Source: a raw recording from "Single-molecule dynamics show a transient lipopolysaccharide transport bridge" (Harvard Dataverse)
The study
The authors label one subunit of the LPS transport machine (LptA, B, C, D or E) and film single molecules by TIRF, which lights only the side of each cell next to the coverslip. These proteins carry LPS from the inner to the outer membrane. The bacteria are inferred to be live Escherichia coli.

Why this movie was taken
It is one of several uninduced controls, to be compared with cells given arabinose to make extra wild-type LptC. Yellow to white is labelled LptA, the periplasmic subunit (dye unknown). Blue is cell bodies from one inverted phase-contrast still taken about 16 s earlier and repeated in every frame, so it cannot show change and may be offset. 150 frames, 0.10 s apart, 0 to 15.2 s, from the start of a 51 s recording; no stimulus is recorded. The crop is 30.7 µm wide, 0.080 µm per pixel, chosen as spot-rich, smoothed, background-subtracted, with fixed contrast and no bleach or drift correction. Spots can vanish by bleaching, blinking or leaving the lit zone; some may be dye on the glass.

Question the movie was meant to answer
How do LptA molecules behave over time in cells without induced extra LptC?

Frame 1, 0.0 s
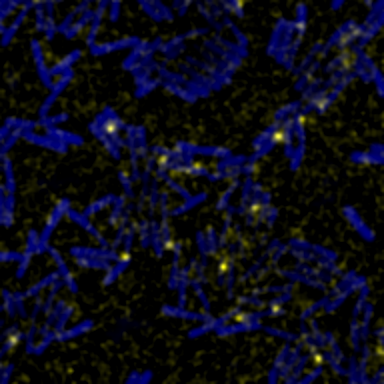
These cells, presumably live E. coli packed in microcolonies, must keep moving LPS from the inner membrane, where its synthesis finishes, to the outer leaflet of the outer membrane. From other work, the ATPase LptB2FG extracts LPS and passes it to membrane-anchored LptC, then along LptA to LptD/E, which inserts it outside. LptA joins LptC to LptD through matching β-jellyroll folds, forming a bridge across the periplasm that LPS slides along. An LptA held in a bridge should stay nearly still, whereas free LptA should diffuse through the periplasm fast enough to blur within about 0.1 s. The recording therefore probes how long LptA stays put at the cells' normal LptC level, as a baseline for cells making extra LptC.

At the start, roughly a dozen compact LptA spots stand out, mostly on or beside cell bodies, while most cells show none. Such sharp spots suggest slow or immobilized molecules, probably LptA docked in bridges, though one frame cannot establish binding. A few lie at cell edges or in gaps, where offset of the earlier cell image or dye on the glass could explain them. Fainter patches over some crowded cells might be mobile or out-of-focus LptA, but similar weak mottling between cells makes that uncertain.

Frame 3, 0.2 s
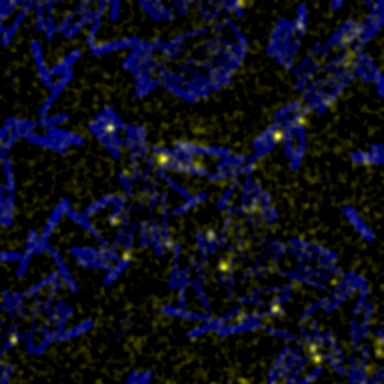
Two LptA populations may be starting to separate: molecules that hold their place and molecules that are seen only briefly. About eight of the bright LptA spots stay within roughly 0.1-0.2 µm across all three time points. A free periplasmic protein diffusing at about 1 µm²/s, a plausible value from other work, would typically travel nearly 1 µm in 0.2 s, so these LptA molecules are probably tethered, as expected in an LptC-LptA-LptD bridge. Dye stuck to the glass would hold just as still, though.

Elsewhere, LptA in one crowded cluster loses its sharp spot by 0.1 s and leaves only a faint haze, and a few other spots dim. By 0.2 s new spots appear over cells that lacked them, one right beside a spot that persists. Such turnover could mean LptA leaving and joining bridges, but bleaching, blinking or movement through the lit zone would look the same, and one-frame appearances cannot yet be called binding.

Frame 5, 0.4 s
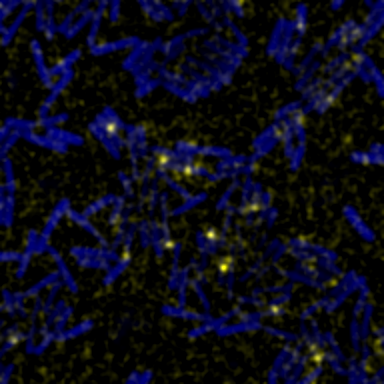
LptA at most of the marked sites keeps its place while turnover continues around it, which strengthens the case for a tethered population. About seven spots, including the bright one in the compact left-hand cluster and the one in the central group, still have not moved by more than about 0.1 µm, now over 0.4 s.

One of the brightest LptA spots fades in place, dimmer at 0.3 s and nearly gone at 0.4 s, without a visible track away. A single fluorophore switching off partway through an exposure would give that intermediate brightness, so bleaching or blinking fits as well as release from a bridge, after which fast LptA would blur.

In the central cluster, LptA that had dimmed at 0.2-0.3 s is compact again at 0.4 s, within about 0.1 µm of where it was at 0.0 s. A held molecule changing dye state or depth therefore explains it more simply than capture of a new, mobile one. Two nearby spots brighten without shifting; that may be blinking or changing depth in the TIRF field rather than new binding.

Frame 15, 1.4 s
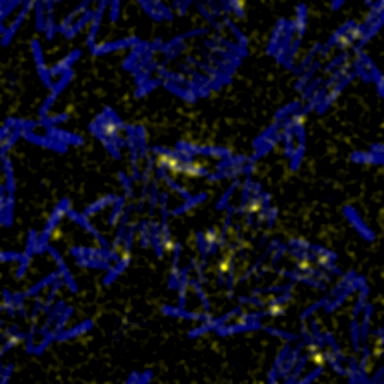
Tethered LptA outlasts the first second: about seven spots, including those in the compact left-hand cluster and the brightest one below the central group, hold to roughly 0.1 µm through 1.4 s. This fits bridges that stay assembled for a second or more, though dye on the glass is still not excluded.

Elsewhere, LptA's visibility is intermittent. A spot just above the brightest one stays visible to 0.8 s, is lost from 0.9 to 1.2 s, then returns by 1.4 s within about 0.3 µm. Permanent bleaching of one dye cannot explain that; blinking, or another LptA using a nearby site, could. In the cluster above it, LptA signal sharpens and dims but stays within about 0.1 µm of one point, so one held molecule changing dye state or depth is likelier than a series of brief captures.

In the upper central group, an LptA spot at the lower edge is compact only from 0.4 to 0.7 s; the elongated signal there at 1.4 s may be several molecules, or one moving during the exposure. Two new spots in a lower-right cluster are too recent to call bound.

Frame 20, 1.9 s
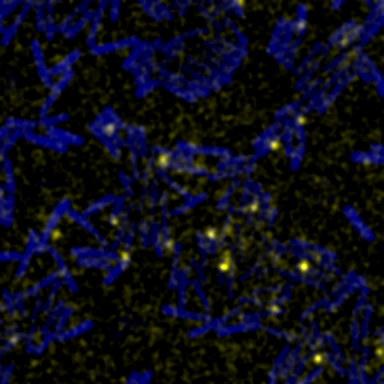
LptA keeps a stable tethered subset, now to 1.9 s, while some of the turnover around it looks like dyes dimming and recovering. The brightest LptA, below the central group, loses only about a quarter of its signal at 1.8 s and is back at full strength at 1.9 s in the same place, so its stay is unbroken. The LptA just above it fades to a weak signal at 1.7-1.8 s and is bright again at 1.9 s within about 0.4 µm. A blink, or a brief change in depth, is the simplest reading; release and recapture by another LptA so quickly is less likely. A short gap is therefore weak evidence of a bridge breaking.

In the upper central group, the elongated LptA signal breaks up within 0.1 s, leaving one compact spot at its left end, which favours several molecules, some of them mobile. To its right, an LptA appears weakly at 1.8 s about 0.8 µm from where a bright one was lost at 0.4 s, then sharpens, possibly joining a bridge. In the lower-right pair, one LptA fades while its neighbour persists but wobbles by about 0.3 µm, perhaps held less firmly.

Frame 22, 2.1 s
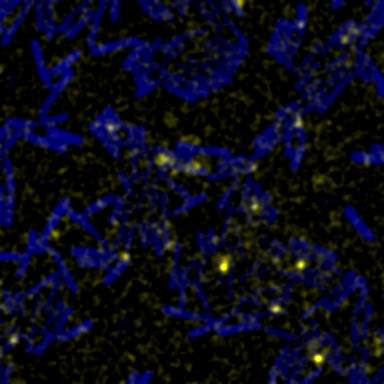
LptA shows both brief and lasting stays at single sites in these 0.2 s. The molecule right of the upper central group, which had sharpened by 1.9 s, dims in place at 2.0 s and is gone at 2.1 s. It was visible for only a few tenths of a second, so the earlier suggestion that it joined a stable bridge is weakened. It may have paused briefly at LptC or LptD, but bleaching or blinking fits equally well.

Another LptA, above the brightest one, stays compact through 2.0 s, then leaves only a weak spot about 0.5 µm away. Release followed by diffusion could do this, though a second, dimmer molecule may already have been there.

In the upper central group, elongated LptA signal returns at 2.1 s beside the persistent left-end spot, supporting mobile molecules repeatedly passing a held one. The brightest LptA and the lower-right one stay within about 0.1 µm, consistent with tethering beyond 2 s.

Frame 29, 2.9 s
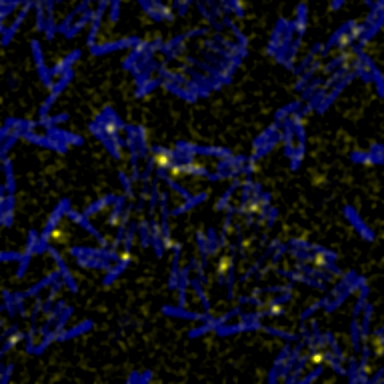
LptA keeps using the same few sites, whether its signal lasts or flickers. In the crowded cluster right of the brightest spot, LptA appears at two places about 1.7 µm apart. Both are lit at 2.2 s, only the second stays strong at 2.3 s, neither is clear at 2.4 s, and both show at 2.7 s. The first dominates at 2.8 s and only the second remains at 2.9 s. Their joint appearance rules out one molecule hopping between them. Blinking of two held LptA molecules is simplest, although fresh LptA could be binding at a long-lived LptC or LptD site.

Beside a left-hand cell, LptA that had been faintly visible at the same point since about 1.3 s brightens at 2.2 s and is still in place at 2.9 s. It need not be newly docked, and its position just off the cell's edge leaves dye on the glass possible. A steadier molecule in the group right of the upper central one, lit since 0.0 s, is lost at 2.2-2.3 s and flashes once near its site at 2.7 s, so a long dark state can follow a long stay.

In the upper central group, a second compact LptA is seen from about 2.6 s beside the persistent one, perhaps a mobile molecule captured. The lower-right LptA still has not moved, extending apparent tethering to nearly 3 s.

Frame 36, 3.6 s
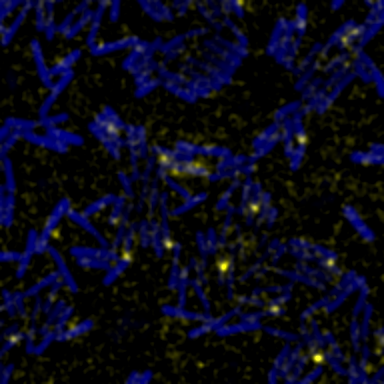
LptA now shows what the end of a stay can look like. At the left end of the upper central group, the persistent LptA signal is brightest at 3.0 s, then drops within one frame to a weaker spot that remains in place to 3.6 s. More than one labelled LptA was probably there, so it should not be read as a single held molecule. One may have bleached, blinked or been released. Diffuse signal along the neighbouring cells then dominates, consistent with mobile LptA, but nothing traces it to this site.

On the right, LptA blurs at 3.3 s, is lost at 3.4-3.5 s and is compact again at 3.6 s about 0.6 µm from its last position, so movement and recapture, or a second molecule, fits better than a blink.

The brightest and lower-right LptA stay put, extending apparent tethering to 3.6 s. LptA left of the brightest one regains full strength in place by 3.1 s and holds, while another, new at 3.5 s beside a right-hand cell, is too recent to call docked.

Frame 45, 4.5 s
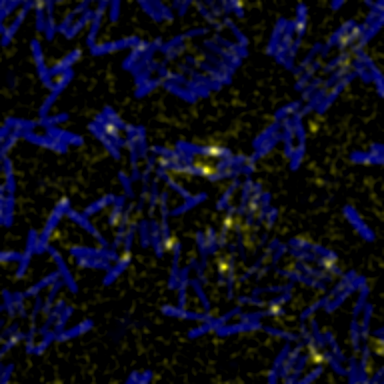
LptA keeps returning to particular sites in the upper central group, while its steadier signal at that group's left end fades. At the lower edge, a compact LptA signal is strong at 3.9 s, diffuse at 4.1 s, then strong again at 4.3 and 4.5 s within about 0.1 µm. That suggests a blinking, held molecule or a lasting docking site refilled from the mobile pool. A second LptA, on the upper cell at 4.5 s, is too new to call bound.

Above the brightest LptA, a spot appears at 4.1 s and one about 1.7 µm away at 4.2 s; by 4.5 s the first position is lit again. So large a step, across crowded cells, probably reflects separate molecules rather than one travelling back and forth.

The LptA beside the right-hand cell is nearly lost by 3.7 s, so no long-lived bridge is evident there. The brightest and lower-right LptA still hold their places, extending apparent tethering to 4.5 s, though glass-bound dye remains possible.

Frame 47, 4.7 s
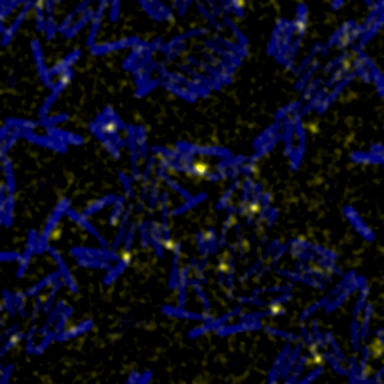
LptA shows a possible intermediate state here: compact enough to see, yet not fixed. The strong signal at the lower edge of the upper central group shifts about 0.5 µm along the group in 0.2 s while staying sharp. That is slower than expected for free periplasmic LptA, so it might be riding on LptC that drifts in the inner membrane. However, weaker signal already lay on that side at 4.5 s, so a second molecule taking over is equally plausible. Either way, the earlier suggestion of one fixed docking site there is weakened. The LptA on the upper cell is gone by 4.6 s, too brief to indicate a bridge.

Above the brightest site, one LptA fades while another, about 2 µm away and already faintly visible, sharpens in place, which favours separate molecules. The LptA in the compact left-hand cluster keeps its site. The usual brightest LptA dims by about 30% without moving; the lower-right one still holds.

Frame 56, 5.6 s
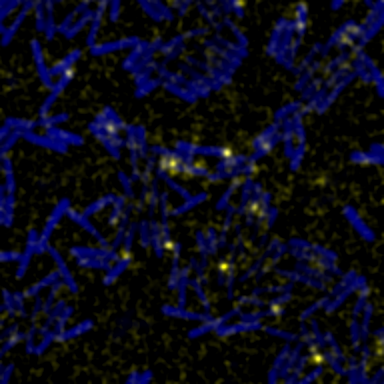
LptA in the upper central group turns over quickly, and its compact signal reappears at other sites. The strong spot at the lower edge, which had been shifting, collapses to diffuse signal by 4.9 s. LptA then spreads along the neighbouring cells at 5.1 s and resolves by 5.3 s into several spots at the left end, about 2 µm away. Release followed by fast diffusion and recapture could produce this, but the several spots show that more than one molecule is involved, and bleaching of one beside unblinking of others fits too. Another LptA appears on the upper cell's end at 5.5 s and holds through 5.6 s, too new to call docked.

LptA in the cluster above the brightest site dims briefly at about 4.9 s and recovers in place by 5.1 s, favouring a held molecule whose dye or depth fluctuates. The brightest LptA regains most of its intensity by 4.9 s, so its earlier dimming was not loss. It and the lower-right one stay put, extending apparent tethering to 5.6 s.

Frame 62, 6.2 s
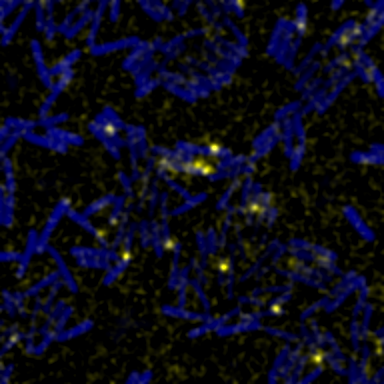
LptA in the upper central group changes partners or positions within tenths of a second, while tethered LptA elsewhere outlasts it. The molecule on the upper cell's end, seen since 5.5 s, wanders about 0.5 µm while dimming from 5.8 s and is barely visible at 6.0 s, so no long-lived bridge is evident. LptA is then seen weakly at 6.1 s about 0.7 µm back along that cell and brightly at 6.2 s about 1.2 µm back. The ordered steps suit one LptA losing its hold, moving and being caught again, though a second molecule remains possible.

Below it, LptA at the left end weakens from 6.0 s as the faint lower-edge signal sharpens, becoming two bright spots about 0.8 µm apart by 6.2 s. At least two labelled molecules are therefore there, and redistribution from the left end is possible but untraced.

A left-hand cell gains a compact LptA by 6.0 s that remains at 6.2 s, perhaps newly docked. The brightest and lower-right LptA still hold, as does the one in the compact left-hand cluster, extending apparent tethering to 6.2 s.

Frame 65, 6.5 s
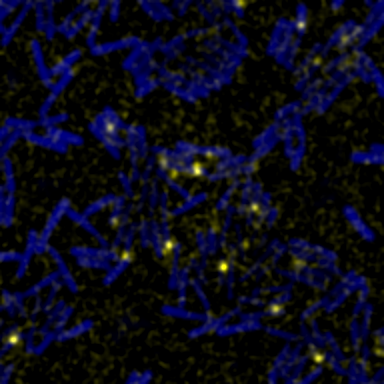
LptA in the upper central group again fails to hold, while tethered LptA elsewhere persists. On the upper cell, the molecule bright at 6.2 s stays within about 0.2 µm through 6.4 s, then drops to a weak signal about 0.5 µm away at 6.5 s. Such a brief stay may be a partial or short-lived attachment ending in release, but bleaching beside a dimmer neighbour fits too. Of the two lower-edge signals, the right one is lost between 6.3 and 6.4 s, leaving a dim spot at the left site. A sharp spot then appears about 0.5 µm from either, so the sites are not fixed, and exchange or slow drift on LptC is plausible.

In the cluster above the brightest site, LptA flares at 6.4 s and dims in place, favouring dye or depth fluctuation in a held molecule. At the lower left, already faint LptA strengthens in place, so it need not be a new arrival. The brightest and lower-right LptA extend apparent tethering to 6.5 s.

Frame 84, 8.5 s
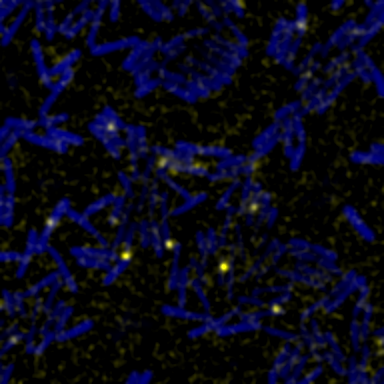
Tethering of LptA appears to end at one long-lived site while others persist. The lower-right LptA holds near full strength through 7.4 s, is partly lit at 7.5 s and is gone from 7.6 s. So abrupt a loss suggests a single dye. Release from the bridge could explain this, but so could bleaching, a long dark state, or loss of dye stuck to the glass. The brightest LptA stays put, extending apparent tethering to 8.5 s; from 7.2 to 8.3 s a second LptA is lit intermittently about 2 µm to its right, so the two are separate molecules.

To the left of the brightest one, a held LptA keeps its site while a second, seen about 0.6-0.9 µm away until 7.3 s, is replaced by a spot about 1 µm farther along at 7.5 s and is gone by 7.6 s. That fits a mobile LptA pausing near a held one, though separate molecules are possible.

In the upper central group, one compact signal at 6.8 s becomes two about 0.8 µm apart at 7.1 s. Their merged signal at 7.2-7.3 s exceeds that of the brightest single spot, so several LptA molecules probably share the site; it then fades to weak, diffuse signal by 8.5 s. On a left-hand cell, LptA builds at one spot from about 7.9 s, perhaps docking.

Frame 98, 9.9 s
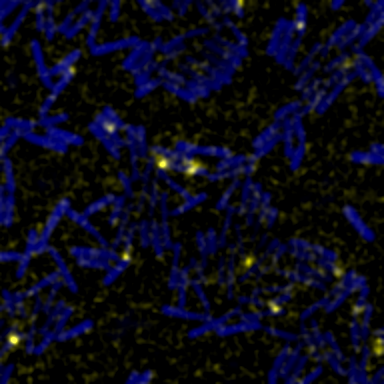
Three of LptA's longest stays end almost together, while other molecules hold. The brightest LptA is at full strength at 8.6 s and nearly gone at 8.7 s; the held one to its left and the one in the cluster above it are both lost between 8.7 and 8.8 s. Each had kept its site since the first half second and vanishes within a frame or two, as single dyes do. Separate cells have no evident reason to break bridges in step, and other held LptA stays bright, so coincident bleaching or dark states is likelier than coordinated release. The signal that was building on the left-hand cell peaks at 8.9 s and is gone by 9.0 s, weakening the earlier suggestion of docking there.

A compact LptA is strong at 9.7 s, about 2 µm from the lost brightest site, and remains within about 0.3 µm at 9.9 s. LptA had been lit near there earlier while the brightest one was still on, so this is a separate molecule or a reused site rather than a recapture. Another LptA at the lower right is bright only from about 9.4 to 9.6 s, too brief to indicate a bridge.

At the left end of the upper central group, LptA brightens from 9.0 s, is elongated at 9.4 s, then compact again, suggesting more than one molecule. The faint lower-left LptA strengthens in place, while the compact left-hand cluster's LptA keeps its site to 9.9 s.

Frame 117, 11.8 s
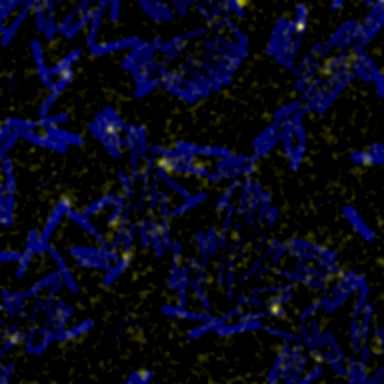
LptA again shows both long and brief stays. At the lower left, LptA stays bright in place through 11.2 s, weakens by 11.5 s and leaves only a faint signal there at 11.8 s. Return to the faint level seen there before it brightened suggests more than one labelled molecule, or a change in depth or dye state. It is not clean evidence of a bridge breaking.

In the upper central group, two strong LptA signals at 9.9 s become diffuse by 10.2 s and broad again at 10.5 s. From 10.8 s a weaker signal remains at the left end, with only flickering to its right. Mobile LptA exchanging around a reused site would fit, as would bleaching within a mixed group. In the sparse lower centre, LptA is lost at 10.2-10.4 s, returns near its place at 10.5 s, is fully bright at 10.6-10.7 s and is then gone, so the first gap was probably a blink or the site was refilled.

LptA in the compact left-hand cluster still holds, extending apparent tethering there to 11.8 s. At the lower right, the site that went dark at 7.6 s shows LptA again from 11.0 s, at less than half its former brightness, and a strong LptA about 2 µm from it lasts only from 11.5 to 11.7 s. A new LptA on a bottom-edge cell, seen at 11.5 and 11.8 s, is too recent to call docked.

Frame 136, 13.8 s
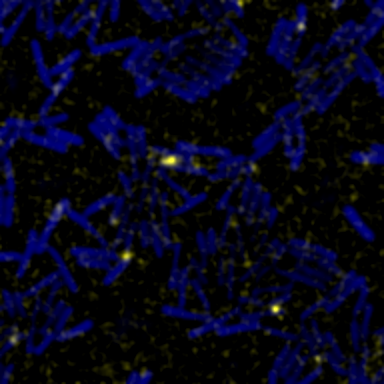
LptA's long stay in the compact left-hand cluster appears to end here. The molecule keeps its site through 13.2 s, weaker by then, and is lost by 13.4 s, with nothing clear nearby. Release from a bridge is possible, but bleaching or a long dark state fits equally well.

On a left-hand cell, a faint compact LptA moves instead of holding. It lies near one place from about 13.4 to 13.7 s, then shifts roughly 1.3 µm along the cell within 0.2 s, weak in between. That is fast enough for free periplasmic LptA between two pauses, though a second molecule could mimic it.

In the upper central group, LptA at the left end weakens by 12.4 s, strengthens by 13.5 s, then becomes very bright and elongated at 13.8 s, displaced about 0.5 µm along the group. Several labelled molecules probably overlap there, through arrival or unblinking, so this is not one stable bridge.

The LptA at a lower-left cell's end and the one in the lower right fluctuate in brightness but stay within about 0.1 µm, so both probably remain tethered. In the sparse centre, a bright LptA lasts only from 11.9 to about 12.5 s and wanders by 0.3-0.4 µm, a stay too short and loose to indicate a firm bridge.

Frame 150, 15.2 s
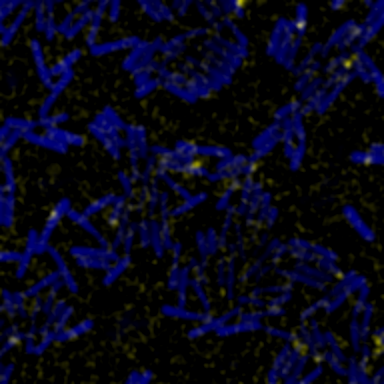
Two of LptA's last bright, steady stays end here almost together. The molecule at the lower-left cell's end holds its site through 14.7 s and the one in the lower right through 14.9 s, and both are gone by 15.0 s, leaving at most weak signal. Abrupt loss from nearly full brightness suggests one or few dyes; bleaching or a dark state explains it as well as release from a bridge. A few dimmer LptA signals, such as one in the small upper-right group, have stayed in place since 0.0 s and remain at 15.2 s.

In the upper central group, the very bright LptA signal collapses to haze by 14.0 s. A compact signal about 2 µm away, at a weakly lit site seen through much of the recording, persists to 15.2 s and is briefly elongated, so separate molecules are likelier than one relocating. On a left-hand cell, the LptA that had just shifted along the cell now wobbles by about 0.3 µm without net drift. It is looser than the steady spots, as an LptA held only by LptC in the inner membrane might be.

At the cells' normal LptC level, apparent LptA stays thus range from tenths of a second to about 15 s, but dye loss and site reuse prevent reading these directly as bridge lifetimes.

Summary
E. coli's Lpt proteins form a bridge across the periplasm: from other work, LptB2FG extracts LPS from the inner membrane, and LptC, LptA and LptD/E pass it to the outer leaflet [PMC8727689]. Held LptA should stay still, whereas free LptA should diffuse fast enough to blur.

From 0.0 s, roughly a dozen compact LptA spots stand out, and several hold within about 0.1 µm for seconds. The one in the compact left-hand cluster keeps its site to 13.2 s. The brightest, below the upper central group, dims slightly at 1.8 s but never goes dark until it vanishes at 8.7 s. The lower-right one holds to 7.4 s, and two others to 14.7-14.9 s. Between them, LptA appears and fades within tenths of a second, especially in the upper central group, where compact and diffuse signals alternate throughout. Visible spots fall by about half over the recording, probably largely through bleaching; dimmer steady signals remain at 15.2 s.

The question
The movie answers this partly. Without induced extra LptC, LptA behaves as at least two apparent populations: nearly stationary molecules, probably docked in bridges, and briefly visible ones that may be mobile or weakly attached. The stationary spots are clear at 0.0, 1.9, 4.7 and 8.5 s; rapid turnover is clearest at 4.7-6.5 s. About four-fifths of apparent stays last half a second or less, while about 15 exceed 3 s. They are not bridge lifetimes: the spot just above the brightest goes dark for 0.4 s and returns nearby, and three long stays, in separate cells, end within about 0.2 s near 8.7 s while other held LptA stays lit, which bleaching or dark states explain more easily than coordinated release. Glass-bound dye remains possible for still spots, some of which lie off the cells.

Two other uninduced fields again show LptA mostly as fixed points. In three induced fields LptA outlines many whole cells, and spots lasting over 2 s wander roughly three times farther. Extra LptC could hold LptA in inner-membrane complexes that drift without being bridged, but labelling may differ and crowded signal makes false tracks likelier.

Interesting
LptA spots are uneven between cells. The large upper microcolony shows a bright compact spot in its interior only briefly, at about 9.5 s, whereas the upper central group has signal almost throughout. Labelling, LptA abundance or bridge number may differ, or some cells may sit outside the TIRF field. The contrast is clear, its cause uncertain. Total LptA staining and a membrane dye in the same cells would test it.

Some LptA seems to move while staying visible. One spot shifts about 0.5 µm at 4.5-4.7 s, perhaps riding on drifting LptC. On a left-hand cell, LptA jumps about 1.3 µm along the cell near 13.8 s, then wobbles by about 0.3 µm to the end, as if a free molecule were loosely caught. Confidence is low, because second molecules could mimic both. Two-colour tracking of LptA and LptC at sparser labelling would test it.

LptA signal returns to nearly the same places in the upper central group, including its left end at 0.0, 1.9 and 8.5 s. Long-lived LptC or LptD sites may capture successive molecules, or held dyes may blink. Confidence is low to moderate. Imaging LptD alongside LptA, with fixed-cell blinking controls and varied laser power, would separate these.

